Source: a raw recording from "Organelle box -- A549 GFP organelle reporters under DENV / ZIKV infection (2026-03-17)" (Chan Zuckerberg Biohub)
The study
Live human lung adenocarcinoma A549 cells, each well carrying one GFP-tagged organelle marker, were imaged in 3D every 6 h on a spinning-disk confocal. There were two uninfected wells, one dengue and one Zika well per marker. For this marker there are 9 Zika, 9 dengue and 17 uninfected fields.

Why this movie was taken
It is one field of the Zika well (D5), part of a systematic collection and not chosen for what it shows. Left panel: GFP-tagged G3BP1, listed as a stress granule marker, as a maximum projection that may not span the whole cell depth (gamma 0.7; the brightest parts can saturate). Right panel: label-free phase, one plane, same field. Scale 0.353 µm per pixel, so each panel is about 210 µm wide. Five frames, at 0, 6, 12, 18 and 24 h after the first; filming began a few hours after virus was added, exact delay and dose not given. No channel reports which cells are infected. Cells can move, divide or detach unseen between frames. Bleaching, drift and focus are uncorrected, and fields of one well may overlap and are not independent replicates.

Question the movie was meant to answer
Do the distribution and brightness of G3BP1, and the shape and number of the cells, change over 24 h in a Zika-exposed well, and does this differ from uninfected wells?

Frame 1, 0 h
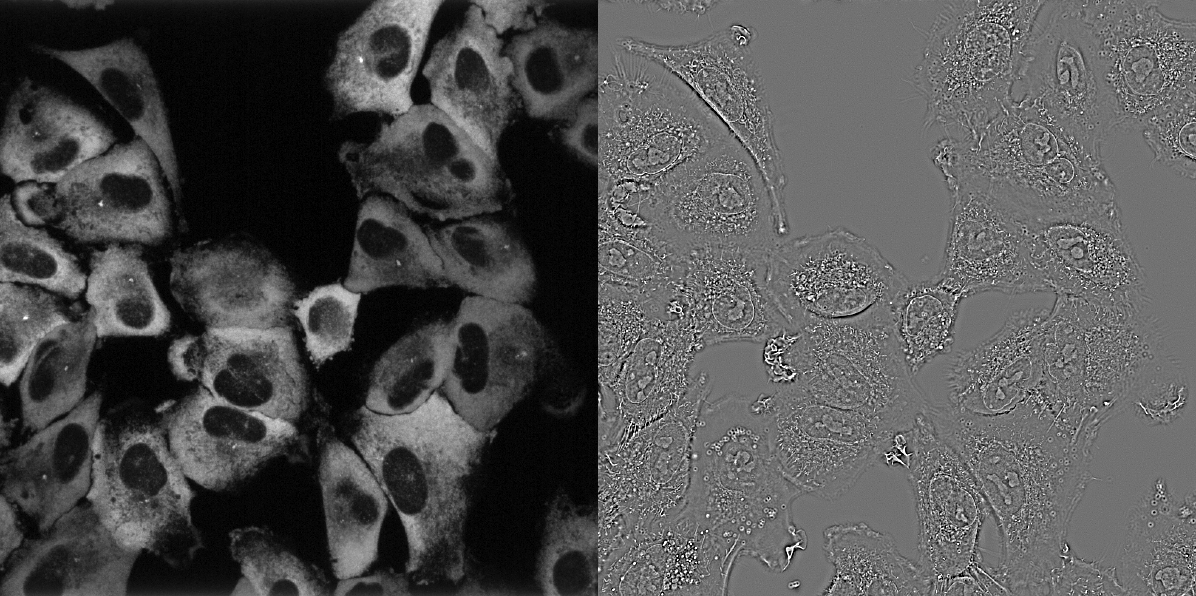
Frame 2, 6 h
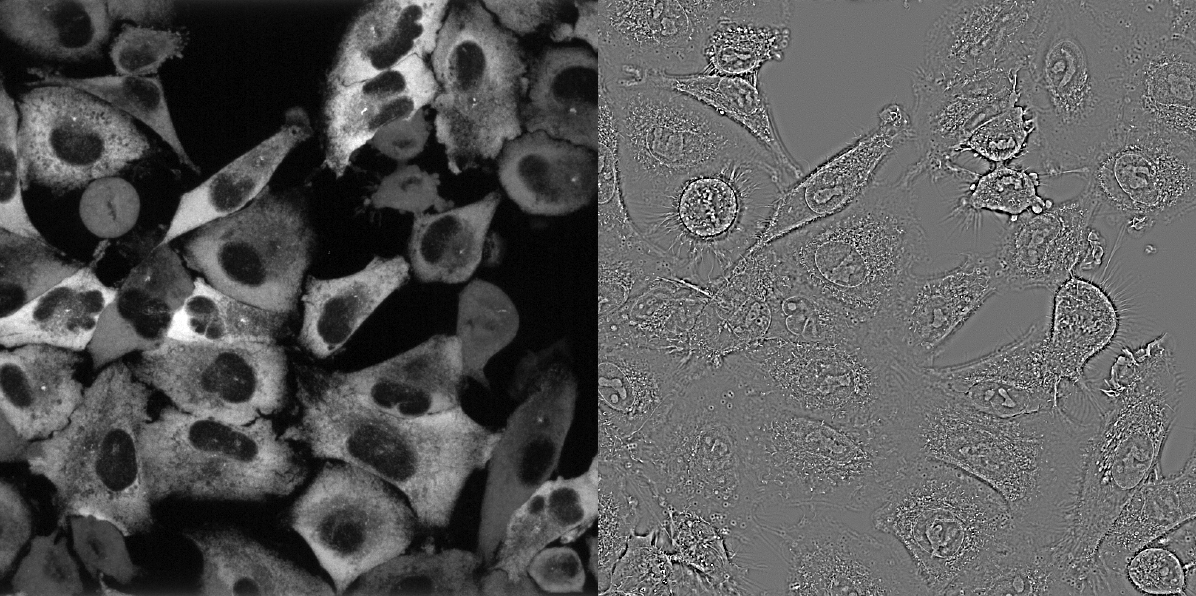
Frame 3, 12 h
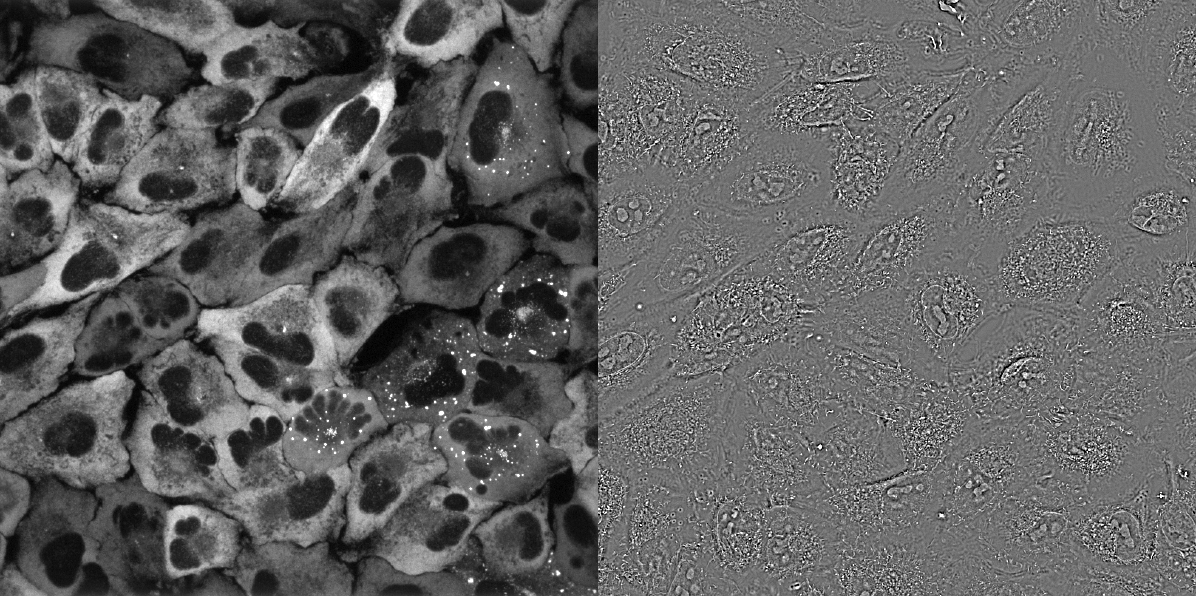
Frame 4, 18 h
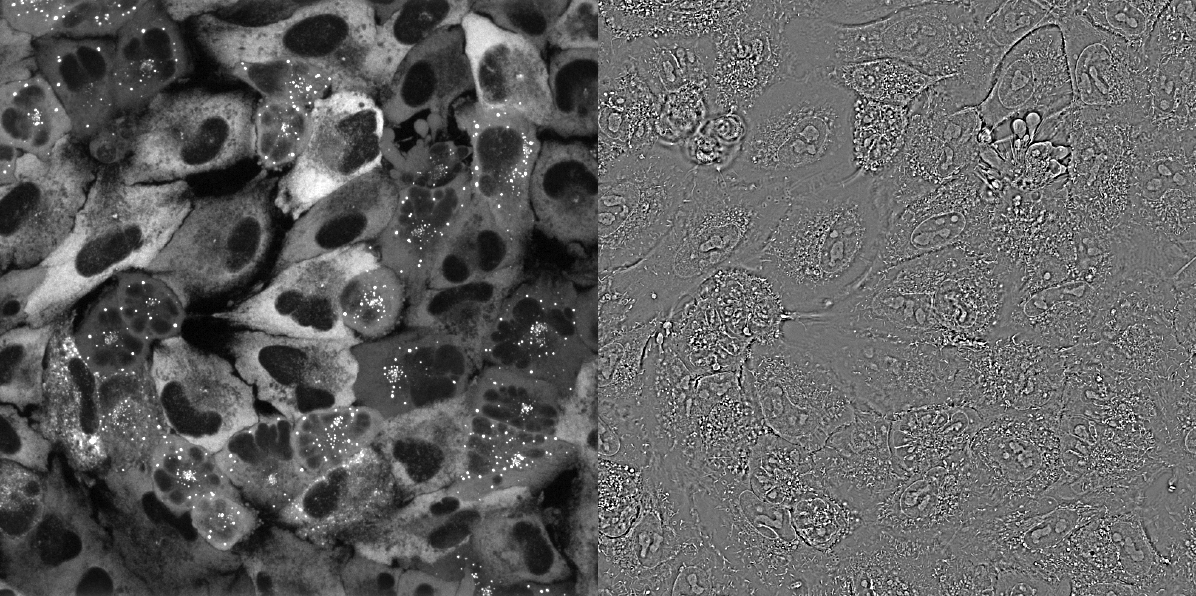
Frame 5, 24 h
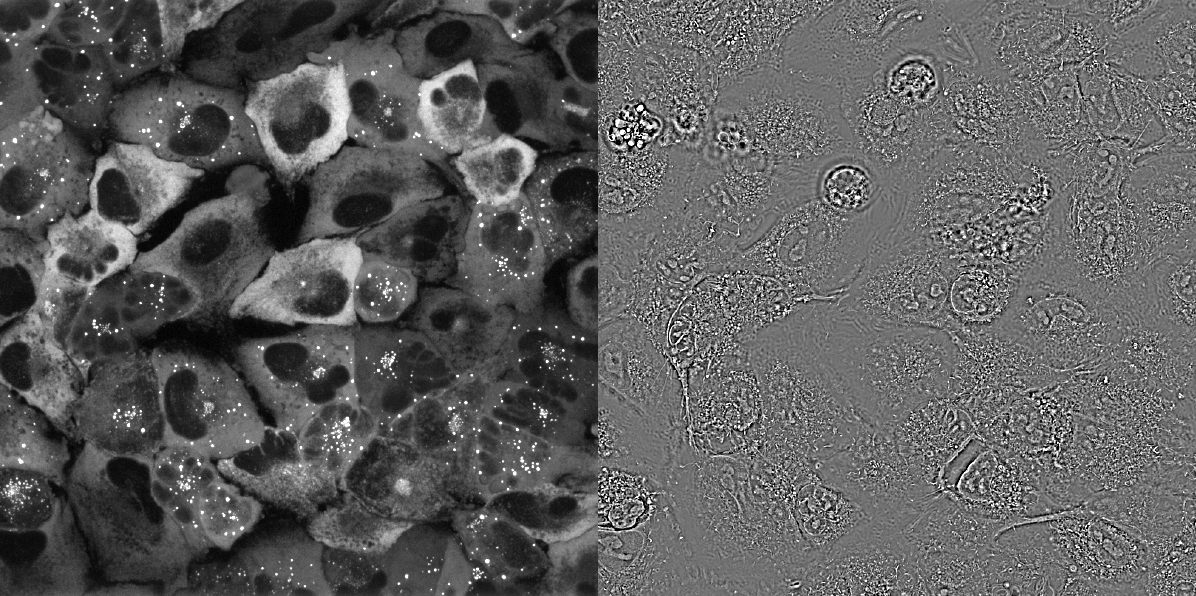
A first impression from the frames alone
Loss of diffuse G3BP1 and of cytoplasmic texture accompanies granule assembly, and low signal may precede it. Seen: the lobed pair is already dimmer and smoother than most neighbours at 12 h, before granules show, and is dimmer still and granular at 18 h. The bean-nucleus cell has bright, mottled G3BP1 at 18 h; by 24 h it is granular, its remaining cytoplasm is dimmer and even, and its nucleus looks larger. Diffuse neighbours keep a mottled cytoplasm. Known: G3BP1 binds mRNA, and mottling in a projection can come from organelles excluding the protein. Inference: the few granules look too small to account for all the dimming, so the cell may also be making less G3BP1, losing polysome- or ER-linked G3BP1, swelling or flattening. A smooth, dim cytoplasm could be an early sign of the state that leads to granules. Low starting expression could explain the pair but not the bean-nucleus cell.

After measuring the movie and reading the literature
G3BP1-dot-forming cells lose background G3BP1 signal
In 6 of 7 tracked events in a Zika-exposed well, cells that formed G3BP1 dots had dimmer G3BP1 in the rest of the cytoplasm six hours later, but a smoother texture was not specific to them, low signal did not reliably come first, and the cause is untested.

The tests that would settle this cannot be run here: volume totals, an inert dye, a translation readout and an infection marker. Two that could be run came out against part of the finding. Texture loss is not specific to cells forming granules, and low signal does not reliably come first.

What survives is dimming. I outlined seven events in one Zika well in which cells went from diffuse to granular G3BP1 within 6 h. Granule-free cytoplasm dimmed in 6 of 7, median ratio 0.72, against 0.96 in seven non-granular Zika cells (p=0.017) and 0.91 in eight uninfected cells (p=0.014). Events were chosen by eye and cells share fields, so the p values are nominal. One converter did not dim at all, and one non-granular neighbour dimmed to 0.78. A single granule-forming cell in an uninfected field also dimmed (0.77, interval reaching 1.05), so nothing ties this to Zika. Sampled patches disagree in part: granular regions were dimmer in only 5 of 9 Zika field-frames.

The loss of texture seen by the first reader is real in the bean-nucleus candidates but not general. Fine texture fell in 4 of 7 events and 3 of 7 non-granular Zika cells (p=0.81), and clearly rose in two events including the lobed pair. The brightness range narrowed in 6 of 7 events but also in 5 of 7 neighbours. Before granules, the pair was dim but not measurably smoother. Low signal went with later granules from 12 to 18 h (p=0.03) and not from 18 to 24 h (p=1.0); uninfected wells hold many dim smooth patches.

Is protein lost or moved? Undecided. Total projected signal changed to 0.95, like non-granular Zika cells (0.94, p=0.90) but below uninfected ones (1.12, p=0.02). Outline error is large, granules saturate, and the projection may miss depth and respond to cell height; the dimming itself could partly arise this way. Granules hold at least 8-16% of signal in four events. I infer entry into granules plus shape change, with reduced production not excluded.

The nearest paper opened, PMC7008361, shows small G3BP1 foci and mRNA decay in A549 cells after RNase L activation; a review reports such bodies in flavivirus infection. Whether these dots are those bodies or stress granules is untested. The dataset has no paper. What is new is only a rough size for the fall in non-granular G3BP1 in a handful of cells, which ordinary recruitment and geometry could explain.

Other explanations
(1) Reduced synthesis or turnover of G3BP1: about 25%. For: converter total 0.95 v 1.12 in uninfected (p=0.02), pair total 0.76, modest G3BP1 decrease in Zika-infected Huh7 cells (PMC6613768). Against: no difference from non-granular Zika cells (p=0.90).
(2) Spreading, swelling or flattening alone: about 20%. For: D7, no granules, area x1.53, median 0.78; U1 area x1.22, median 0.82. Against: Zbig and the pair dim with smaller outlines; Z0big does not dim with a larger one.
(3) Projection, masking or selection artefact: about 10%. Outlines and cells were chosen by eye, granule halos affect texture, and a partial-depth projection can shift with cell height.
(4) Bleaching or field-wide fading: about 3% as sole cause; uninfected cells fall to 0.91, so it may add a little.
(5) Smooth dim state precedes granules: about 10%. For: p=0.03 in one interval. Against: p=1.0 in the next, ordinary texture in the pair, dim smooth patches in uninfected wells.
(6) Mis-tracking across 6 h: possible for the ZIKV_4, ZIKV_0 and uninfected converters; unlikely for C2 and C3.

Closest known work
All opened at passages, not in full. Nearest: PMC7008361, live imaging and IF of G3BP1 in A549/U-2 OS: dsRNA activates RNase L and small punctate G3BP1 foci form with mRNA loss. Same: cell type, small foci. Differs: poly(I:C), and the passages read do not measure the non-granular pool. PMC10830107: fixed A549, Zika and West Nile; quantifies G3BP1 in granules and cytosol with or without a drug for West Nile. PMC11234502: review; such bodies occur in flavivirus infection. PMC8177694: dengue-infected A549 often activate RNase L. PMC6613768: Zika in Huh7, modest G3BP1 decrease. PMC10312499: polysome collapse and mRNA condensation fluidise cytoplasm. Left as new: only a size, in live Zika-exposed cells, for the fall in non-granular G3BP1 at granule onset.

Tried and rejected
Automatic nuclear segmentation failed on lobed nuclei. Small discs gave unstable texture. My first reading, that texture falls with granules at near-constant total, rested on three main-movie cells; measuring all 7 events against 7 Zika and 8 uninfected non-granular cells removed the texture claim and weakened the conserved-total claim. Brightness-matched patch texture: granular below granule-free Zika at 65-100 (0.089 v 0.102; 0.074 v 0.097), near uninfected (0.087; 0.078), but HIGHER than both at 100-140 and mixed when dim. Patches count neighbours' dots and are not independent. Not testable here: 3D totals, inert dye, puromycin, RNase L knockout, finer time steps, infected-cell identity.

